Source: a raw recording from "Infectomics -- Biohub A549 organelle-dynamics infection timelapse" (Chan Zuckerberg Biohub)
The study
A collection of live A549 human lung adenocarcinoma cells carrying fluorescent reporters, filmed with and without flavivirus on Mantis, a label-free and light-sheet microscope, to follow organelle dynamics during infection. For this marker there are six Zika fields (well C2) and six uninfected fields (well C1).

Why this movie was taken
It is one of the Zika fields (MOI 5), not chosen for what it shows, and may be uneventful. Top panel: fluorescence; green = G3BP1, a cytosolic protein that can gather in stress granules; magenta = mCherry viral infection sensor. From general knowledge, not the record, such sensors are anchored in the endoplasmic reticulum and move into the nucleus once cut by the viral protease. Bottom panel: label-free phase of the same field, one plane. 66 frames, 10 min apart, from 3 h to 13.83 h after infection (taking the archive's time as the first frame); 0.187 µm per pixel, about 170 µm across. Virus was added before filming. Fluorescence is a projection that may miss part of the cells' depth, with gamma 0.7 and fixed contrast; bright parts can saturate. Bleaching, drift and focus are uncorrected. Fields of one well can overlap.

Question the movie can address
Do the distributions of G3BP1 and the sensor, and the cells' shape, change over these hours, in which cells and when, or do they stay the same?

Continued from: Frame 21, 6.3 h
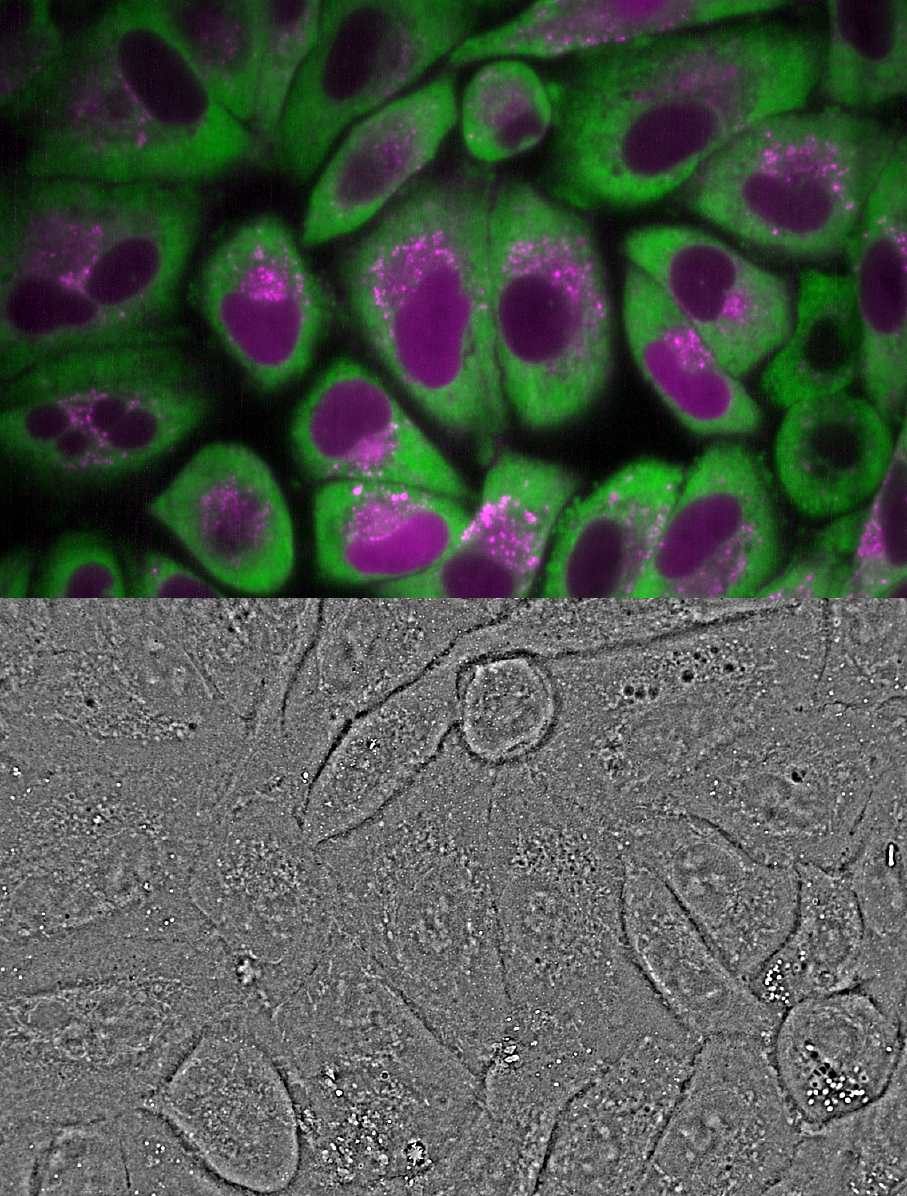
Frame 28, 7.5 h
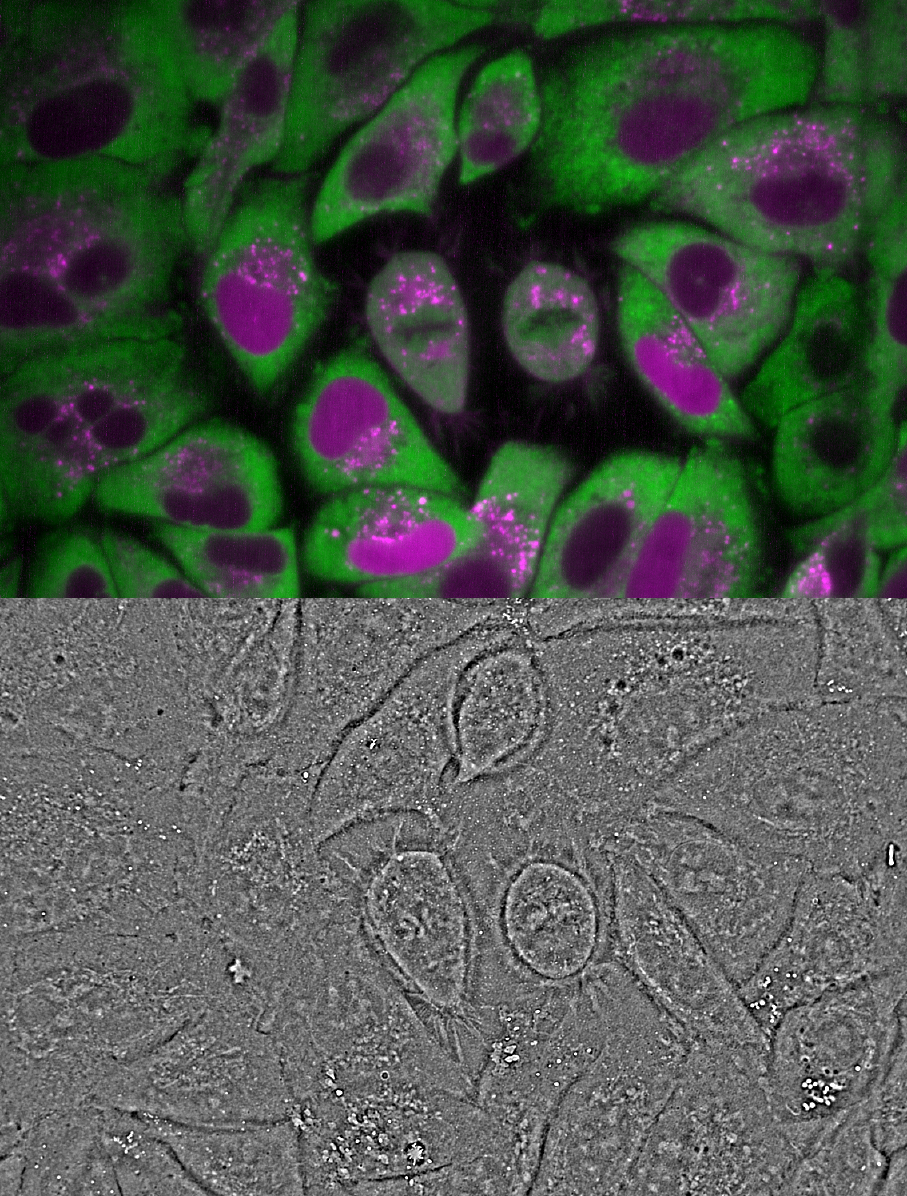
Both central A549 cells enter mitosis, probably as synchronous sisters, and the mCherry-positive left cell shows that reported protease activity need not stop cell-cycle entry. At 7.3 h both are spread with intact nuclei. By 7.5 h they are compact, tethered by retraction fibres, with G3BP1 throughout except a dark, probably metaphase, chromosome plate. Sensor puncta lie on both sides. Breakdown of the envelope disperses the left cell's nuclear mCherry, so its disappearance is not reversal of cleavage.

At the lower left, another cell rounds with a plate-like band at 6.5 h, is two bodies at 6.7 h, and by 7.0 h has two spreading daughters with dim, G3BP1-free nuclei.

The small upper cell lengthens slightly into a teardrop but keeps its tall, refractile border and does not divide, which favours sustained contraction or weak adhesion over mitosis. The lower droplet-laden cell flattens undivided, so its rounding was probably reversible.

Nuclear mCherry strengthens in the lower-edge and lower sister-like cells, and rises in the cell above the lower-edge one and in the right-hand cell of the lower pair. It nearly doubles in the large upper-right cell since 6.3 h, from a very low start. G3BP1 still forms no stress granules.

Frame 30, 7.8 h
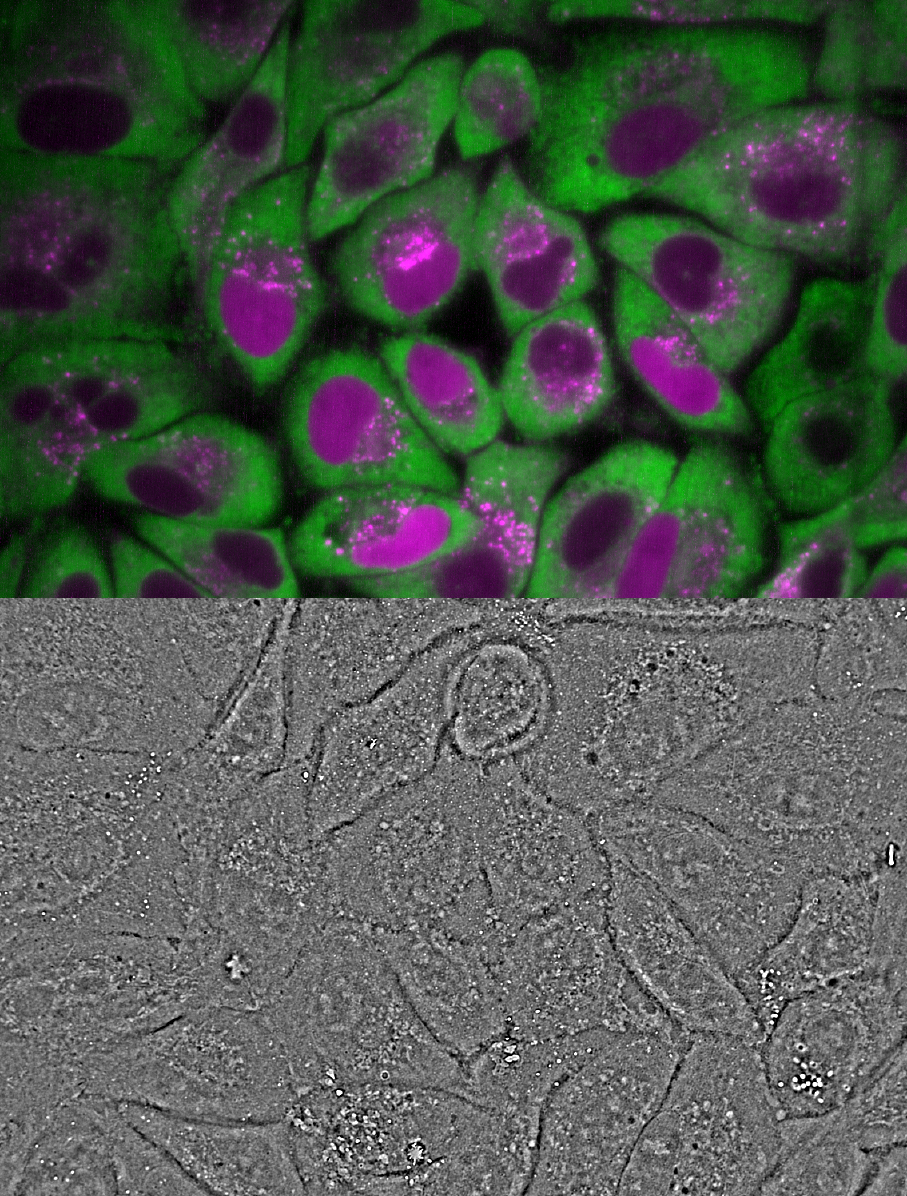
Both central A549 cells complete division, and the left cell's daughters rapidly regain nuclear mCherry. At 7.7 h four angular daughters are respreading, with re-formed nuclei that exclude G3BP1 but are still dim in mCherry. By 7.8 h both left-cell daughters have bright, smooth nuclei and their cytosolic haze has thinned, while the right cell's daughters stay much dimmer. Resumed nuclear import probably recaptures mCherry already cleaved in the mother and dispersed at envelope breakdown; fresh cleavage may add to it. This supports the earlier reading that its disappearance was not reversal, and shows the reporter signal being inherited.

The left cell's upper daughter receives most of the puncta, matching their richer side of the metaphase plate, so organelles partition unequally while the diffuse pool reaches both.

The small upper cell becomes rounder again with its nuclear edge obscured, so renewed contraction is likely and mitosis is not excluded. G3BP1 forms no stress granules.

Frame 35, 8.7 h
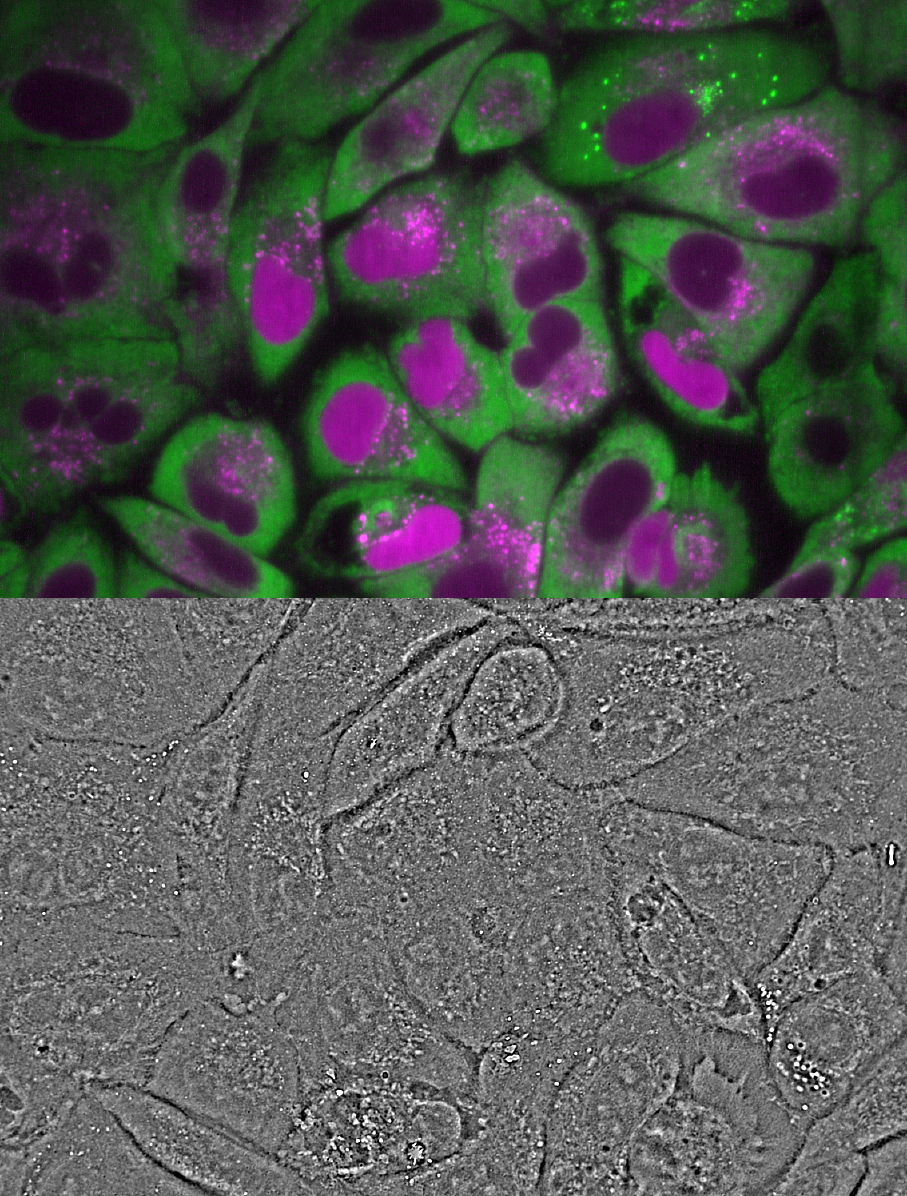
The first clear stress granules assemble here: within ten minutes, at 8.0 h, the large upper-right A549 cell gathers G3BP1 into many cytoplasmic foci as its diffuse pool dims. By 8.2 h the scattered foci are fewer, so some fuse or dissolve, while a cluster of fine foci forms beside the nucleus and grows through 8.7 h. Its nuclear mCherry has roughly doubled since 6.3 h while most dim nuclei stayed flat, so early protease activity is plausible, although some uninfected nuclei reach this level too. In other work, PKR and the unfolded-protein response can drive granules in Zika-infected cells (PMC6613768); the trigger here is not shown. Cells at the top and lower-right edges also assemble foci, coarse in the latter from 8.2 h. Most cells with brighter mCherry nuclei keep G3BP1 diffuse, so granules do not simply scale with reported protease activity.

The lower-edge cell, strongly mCherry-positive, develops a large G3BP1-free vacuole from 8.0 h that enlarges and persists, unlike the transient vacuoles seen earlier in its neighbour. The lower sister-like cell gains cavities by 8.7 h. Zika causes ER-derived vacuolation in other cells, but origin is unresolved here. A lower-right mCherry-positive cell abruptly contracts, leaving a spiky edge and a creased nucleus.

The small upper cell stays round and undivided, favouring contraction over mitosis.

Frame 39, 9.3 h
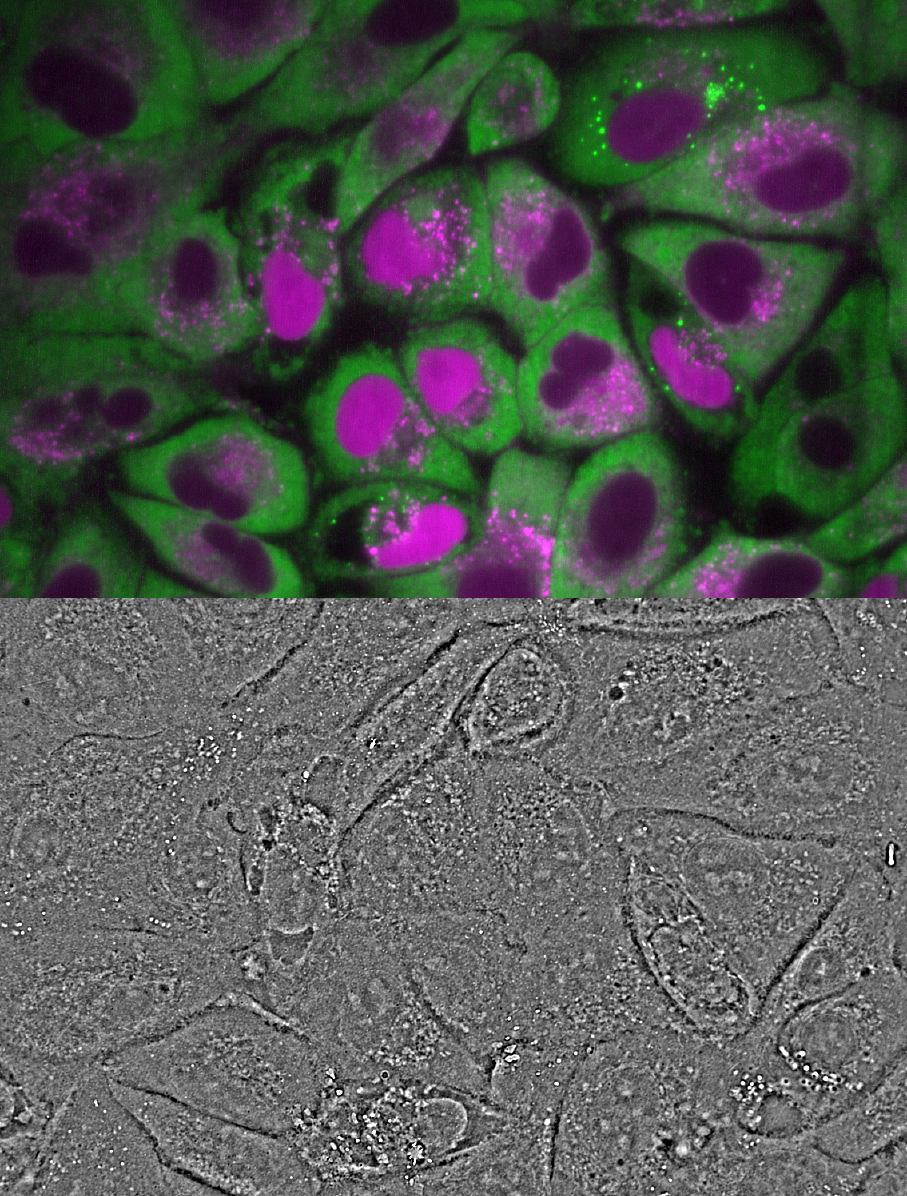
The first A549 death here follows the abrupt contraction noted at 8.7 h. Within ten minutes the spiky, mCherry-positive lower-right cell becomes a coarse, blebbed mass in phase, its nuclear mCherry vanishes from its place and only scraps of G3BP1 remain. By 9.0 h it is gone, either broken up or detached. Apoptosis is plausible, though lysis would also release both proteins, and a viral cause is unproven.

Cavitation spreads among cells with reported protease activity. The tall mCherry-bright cell left of centre shortens from 8.8 h, develops a ragged edge and has G3BP1-free cavities at both ends by 9.3 h. The lower sister-like cell keeps its cavity, its cytosolic G3BP1 thins and a few small foci appear from 9.0 h; the vacuolated lower-edge cell shows sparse foci too. These could be late stress granules, so strong reported protease activity does not exclude them.

The upper-right cell's granules persist, increasingly gathered near its nucleus, perhaps by microtubule transport. The left cell's daughters stay bright and the right cell's dim, so their difference is stable.

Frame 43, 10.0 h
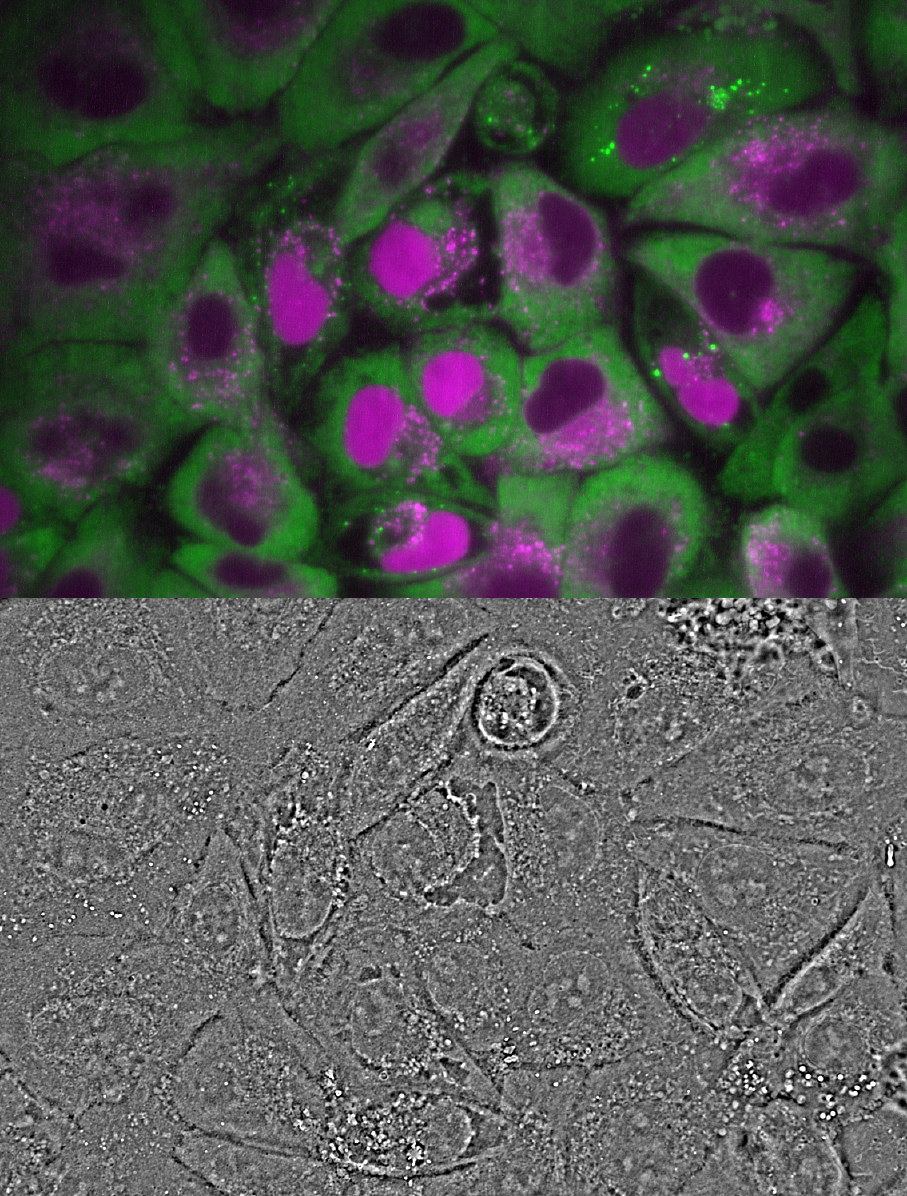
Retraction and loss of cytosolic G3BP1 now spread through the A549 cells reporting protease activity. The puncta-rich upper daughter of the left central cell pulls away from its dim neighbour from about 9.7 h. By 10.0 h its edge is ragged in phase, its cytosolic G3BP1 is thin and sensor puncta line the new gap. This repeats the tall cell's course, so some supposed cavities there may have been exposed substrate rather than vacuoles. Both nuclei stay mCherry-bright, so neither has lysed. The lower sister-like cell's nucleus pinches into two lobes from 9.8 h, perhaps squeezed by neighbouring organelles or early in dying, while its few G3BP1 foci become more conspicuous.

The small upper cell shrinks into a refractile, coarse sphere and its G3BP1 dims and becomes patchy, suggesting death or detachment after prolonged contraction. It lacks clear nuclear mCherry, so its decline cannot be tied to reported protease. A coarse mass appears at the top edge from 9.8 h, possibly another dying cell. The upper-right cell's stress granules persist.

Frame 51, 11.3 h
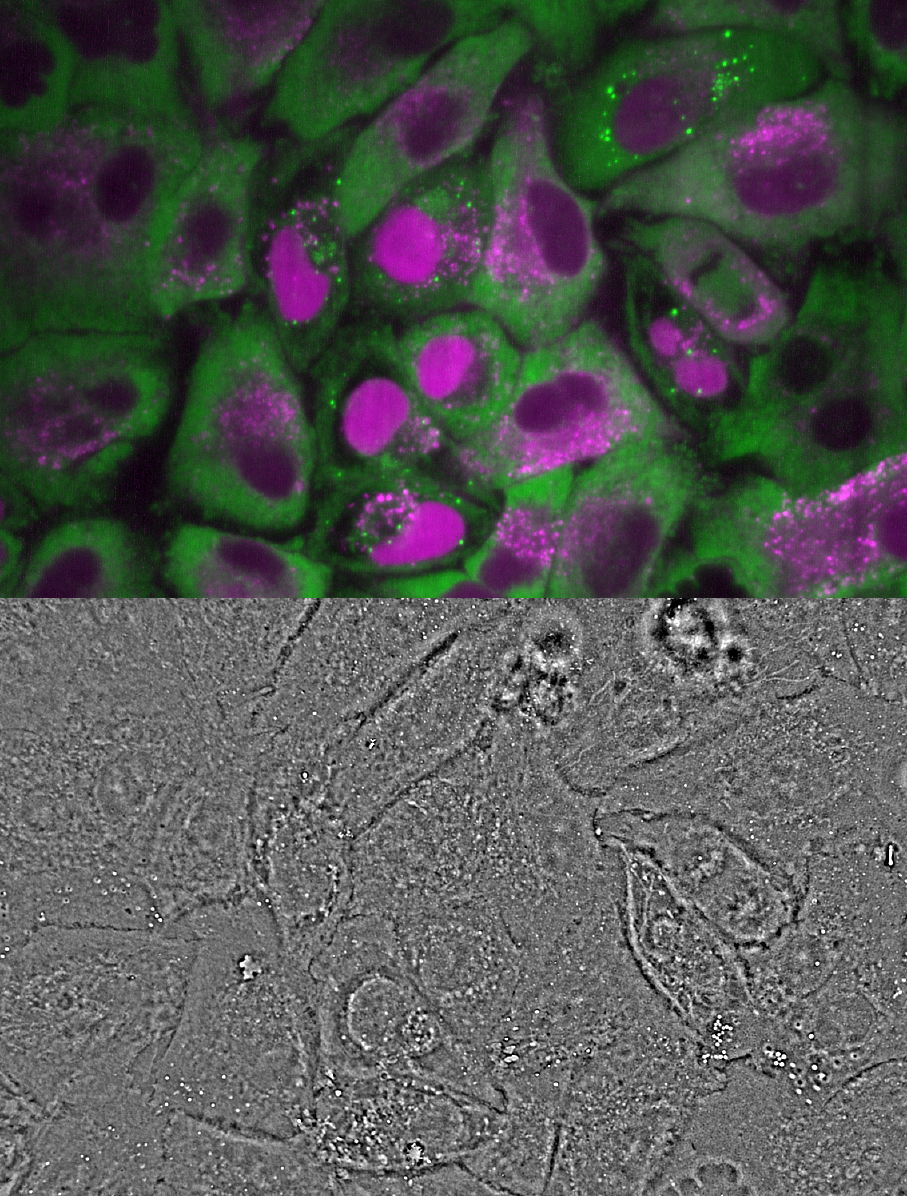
Retraction proves reversible in a cell reporting strong protease activity. The puncta-rich upper daughter closes its gap by 10.8 h, regains cytosolic G3BP1 and meets its dim neighbour again, so the earlier loss was not a committed step toward death. Small G3BP1 foci now appear in its cytoplasm, possibly stress granules. The mCherry-bright cell below instead thins and becomes ragged from 10.2–10.5 h, so retraction is staggered between cells.

The small upper cell does die: its sphere breaks into coarse remnants between 10.8 and 11.2 h and its G3BP1 disappears.

Two cells with little nuclear mCherry enter mitosis. The sensor-rich cell beside the lower-edge cell rounds at 10.7 h with an irregular chromosome region; the half in view is in telophase at 10.8 h and has a re-formed, G3BP1-free nucleus by 11.0 h. In the triangular cell, sensor puncta indent the nucleus from about 10.5 h and a deep groove crosses it by 11.2 h, perhaps from centrosomal microtubules pressing on the envelope before breakdown. At 11.3 h the cell is compact, and G3BP1 fills the former nucleus around a dark, probably chromosomal band.

The lower sister-like cell's nucleus becomes more lobed. The upper-right cell's granules persist.

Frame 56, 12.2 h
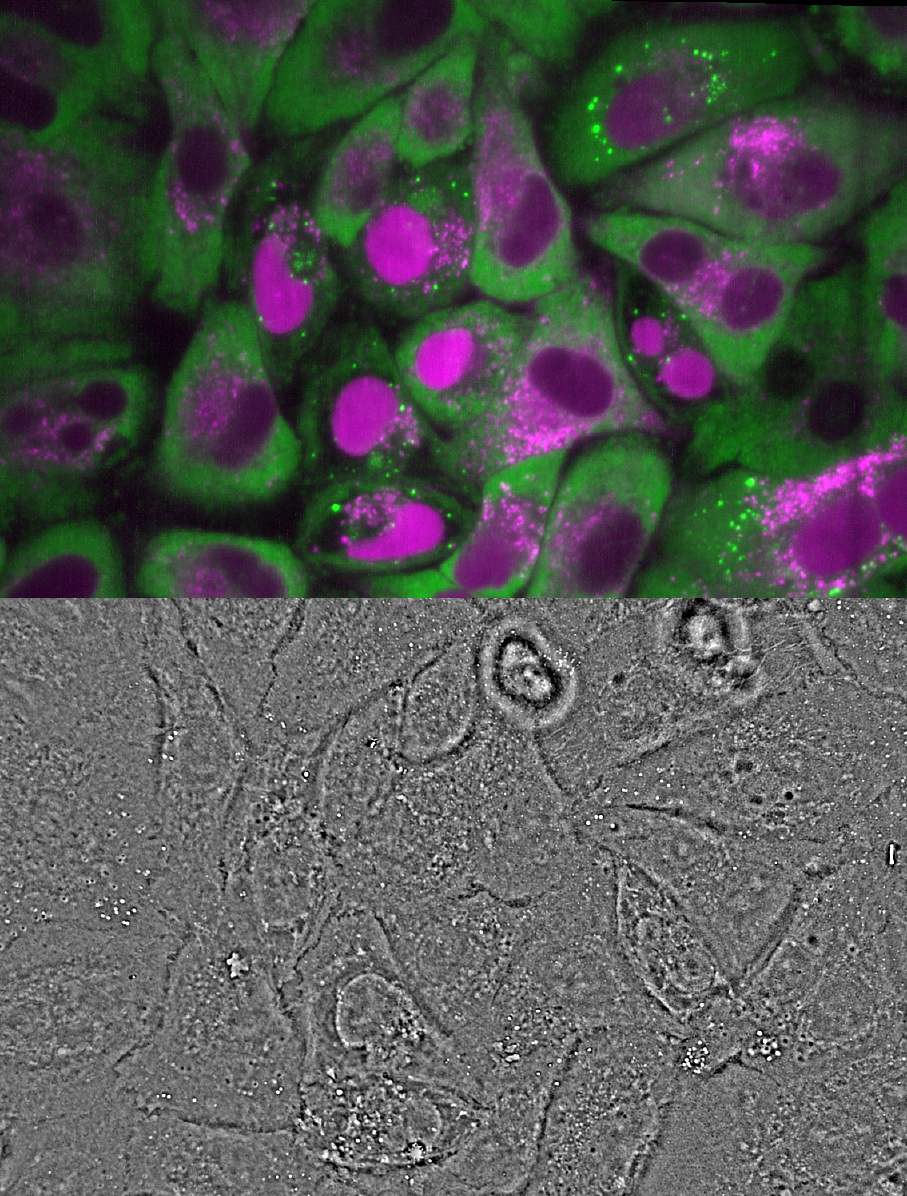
Another A549 cell now mounts a clear stress-granule response. In the sensor-rich cell at the lower-right edge, G3BP1 is still diffuse at 11.5 h; coarse foci assemble by 11.7 h and persist to 12.2 h as more of the cell comes into view. Its nuclear mCherry is above that of the upper-right cell but still modest for a cell so rich in sensor, so strong granule assembly may belong to an early phase of infection, before viral suppression takes hold. So few cells cannot prove this, and the mCherry-bright cells still carry smaller, scattered foci.

The triangular cell is two daughters by 11.5 h, confirming its mitosis, and the elongated upper cell rounds at 11.7 h and divides by 11.8 h. All four respread with dim, G3BP1-free nuclei. The elongated cell was one of the round pair respreading at 3.0 h; dividing again less than nine hours later would be very short for A549, so that pair may not have been newborn, or more time may pass between frames than labelled. Beside the lower-edge cell, the daughter formed near 11 h begins to accumulate nuclear mCherry.

The mCherry-bright cells stay intact. In two, the nucleus curves around a puncta-rich region, and the tall cell holds hazy G3BP1 there. In A549 cells Zika replication vesicles can cluster on one side of the nucleus (PMC13288479), and G3BP1 can associate with replication complexes (PMC6613768), but neither is resolved here.

